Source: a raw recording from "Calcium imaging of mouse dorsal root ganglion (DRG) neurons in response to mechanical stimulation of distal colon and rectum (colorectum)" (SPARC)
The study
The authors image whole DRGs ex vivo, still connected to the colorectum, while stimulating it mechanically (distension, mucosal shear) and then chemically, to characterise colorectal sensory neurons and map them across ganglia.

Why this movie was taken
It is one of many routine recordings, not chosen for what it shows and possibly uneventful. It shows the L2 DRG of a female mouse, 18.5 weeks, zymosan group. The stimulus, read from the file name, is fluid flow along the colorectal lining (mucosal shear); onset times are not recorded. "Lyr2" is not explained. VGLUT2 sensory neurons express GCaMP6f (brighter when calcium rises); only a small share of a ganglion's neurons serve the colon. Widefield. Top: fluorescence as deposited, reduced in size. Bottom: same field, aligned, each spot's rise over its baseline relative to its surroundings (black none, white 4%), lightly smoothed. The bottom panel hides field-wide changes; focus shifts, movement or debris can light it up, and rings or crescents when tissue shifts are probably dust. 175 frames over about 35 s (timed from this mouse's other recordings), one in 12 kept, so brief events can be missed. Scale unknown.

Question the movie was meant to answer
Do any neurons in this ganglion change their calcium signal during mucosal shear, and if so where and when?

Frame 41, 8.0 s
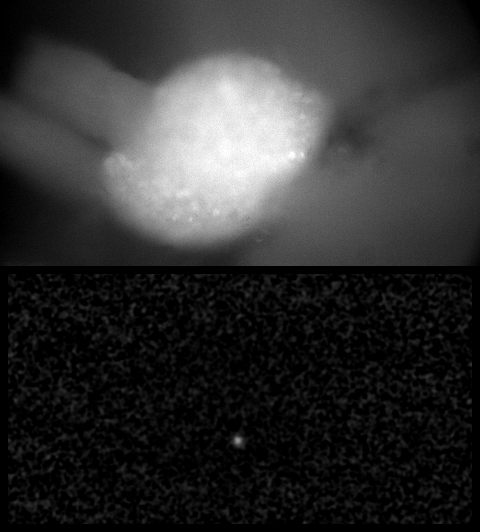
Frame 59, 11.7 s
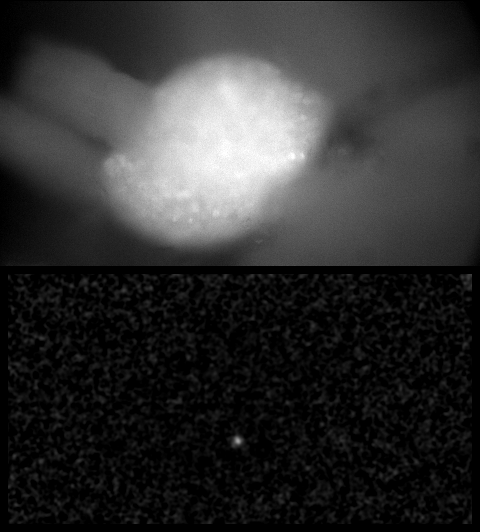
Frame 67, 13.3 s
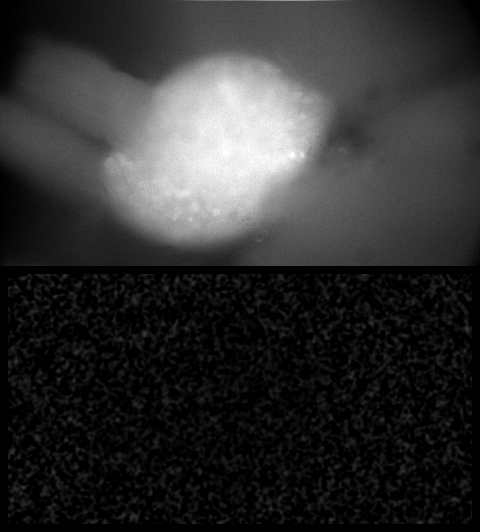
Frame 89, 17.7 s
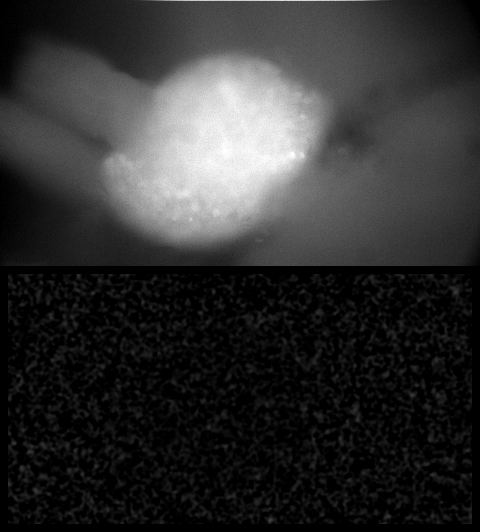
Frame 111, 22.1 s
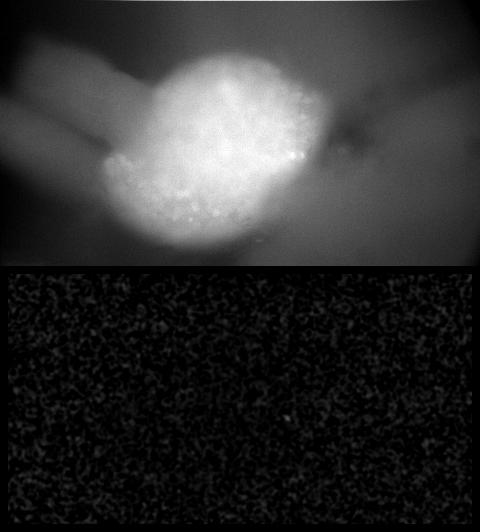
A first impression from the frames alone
Interior neuron fires a non-adapting bout that ends abruptly, then a lone brief rise 11 s later. Seen: a fixed, round GCaMP6f rise lasts from 7.8 to about 12.3 s. It fluctuates between about 1.2 and 4%, peaks late (10.9 s), and is gone within about a second. A short rise of nearly 2% returns at the same place around 22.9 to 23.3 s. Established: clearance can only lower the signal, so each recovery needs fresh calcium entry. Inference: a bout that is strongest late and then stops fits neither a rapidly adapting response nor simple adaptation to steady flow. It could be a timed flow pulse, activity evoked by a colon contraction, or spontaneous bursting, which inflammation might promote. The notes say the same position was active in an earlier recording, which supports a real, recurring source.

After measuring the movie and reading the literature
One sensory nerve cell fires sporadically, not reproducibly
A single nerve cell inside a mouse sensory ganglion really did light up for about 4.5 seconds and again briefly 11 seconds later, but the long burst did not recur in any of four other recordings and the cell's activity was not measurably tied to gut stimulation, so it is most likely ordinary irregular firing.

What cannot be tested comes first: there is no flow log, no period without stimulus, and no recording with the colonic nerves cut. The cause of this event is therefore inferred.

The event is real. Inside a mouse L2 ganglion one soma brightens at 7.8 s, stays up until about 12.3 s, and brightens weakly at 22.9-23.7 s. The bout reaches 3.84% (three-frame mean) while none of 400 control spots passes 0.91%. The source is a fixed disc and the signal falls with a time constant of about 0.42 s, so the abrupt end needs only that firing stopped. Two similar humps make it up; 'strongest late' is weakly supported.

The deposited stack seems already aligned in whole-pixel steps, which flip almost exactly during the bout. That is a coincidence: signal is 2.53 and 2.54% in the two states, and simulated shifts or blur change it by less than 1%.

The shifts also give a clock. Restored, they show the ganglion moving in about 5 s steps during distension, as published protocols predict. By inference, flow here ran from about 5 to 27.5 s, so the bout started nearly 3 s late and ended with flow apparently on.

Is it a flow response? The long bout occurs in 1 of 5 recordings of this ganglion and in 1 of 2 shear runs. An injected copy would have been visible in the other shear run unless strongly defocused. The cell has short 1-2% events in all four other recordings, two of them barely above controls. Events above 1% fall in inferred stimulus periods in 6 of 7 cases against 4.3 expected (p 0.15); above 0.75%, 7 of 11 against 6.6 (p 0.54). With so few events a modest drive by the gut remains possible, and the larger events lean that way. An event before tissue movement looked like spontaneous firing, but the cell was already bright at the first frame, so it may be a start-of-recording decline. In a saline L6 ganglion several cells do respond within the distension steps by 5-12%, and multi-second bouts occur there too; inflammation is not needed for bouts, though its role here is untested.

The best reading, only moderately favoured, is irregular firing of one sensory neuron. The nearest paper opened, PMC7991386, reports shear-evoked transients in the same preparation but in male mice; transients summate above 0.5 Hz, and spontaneous transients in DRG are known from inflammatory pain models. A classical mucosal afferent, silent at rest and blind to distension, fits poorly. What is left as new is the timing of a single cell in a single trial.

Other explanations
1. Flow- or distension-driven colonic afferent (muscular-mucosal or low-threshold type), about 35%. For: 6 of 7 events above 1% are stimulus-on; both main-movie events are in inferred flow. Against: p 0.15 and 0.54, no repeat of the bout in 1 of 1 other shear run, onset about 2.8 s after first movement and end about 15 s before the late step.

2. Response to a colon contraction, about 6%. For: would explain irregular timing. Against: the main movie's displacement drifts smoothly through the bout. No pressure or colon record: untested.

3. Zymosan-promoted bursting (a cause for the best explanation, not an alternative to it): untested. Multi-second bouts also occur in the one saline movie opened, so inflammation is not needed for bouts as such; different ganglion, sex and stimulus, so no comparison of rates.

4. Artefact of motion, focus, debris or alignment, under 3%.

5. Two overlapping cells making the two humps, under 5% (centroids about 1 px apart; widefield cannot exclude it).

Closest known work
Nearest: PMC7991386 (opened): same preparation and stimulus, shear-evoked GCaMP6f transients in single DRG neurons below 2 Hz, single-spike transient 1.31 s. Differs: males; no cell with this timing described. Left as new: only the particular timing of one cell in one trial.

PMC6513768 (opened): 791 L5-S1 afferents to 5 s distension steps and shear; recovery in 1-2 s, summation above 0.5 Hz, enough for a fluctuating plateau. Differs: not L2; no delayed bout in passages read.

PMC6288476 (opened, passages): mucosal afferents are generally silent at rest, answer light stroking with a brief burst, ignore distension. Cell A, weakly active in all 3 distension runs, fits poorly.

PMC3791392 (opened, passages): maintained calcium discharge in colonic endings during stretch, none when slack. Differs in site and in A's early stop.

PMC11017743 (opened, passages): spontaneous calcium transients in L4 DRG in inflammatory pain models. Differs: in vivo, somatic nerve, GCaMP6s, and silenced by lidocaine, a test lacking here.

PMC6971316 (opened, passages): ex vivo mouse splanchnic recording quantifies ongoing discharge; multiunit, no imaging.

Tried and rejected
Rejected: drifting particle; alignment-flip artefact despite its coincidence with the bout, and focus change; 'strongest late' as a firm feature; Lyr1 and Lyr2 shear files as simultaneous focal planes: displacement differs and cell A's traces correlate 0.13. Withdrawn after checking: the event before movement as evidence of spontaneous firing. A simple binomial p in my first draft (0.16) is replaced by a circular-shift test (0.15 and 0.54). First plots used wrong names for two folders: other3 is Lyr1_3s, other4 is Lyr2_4d; corrected from a check. The first registration script failed. The bright ramp in the top pixel row, starting about 11-12 s in the five L2 movies, was treated as a camera feature. In the saline movie some traces are contaminated by motion, so only cells with flat baselines were relied on.

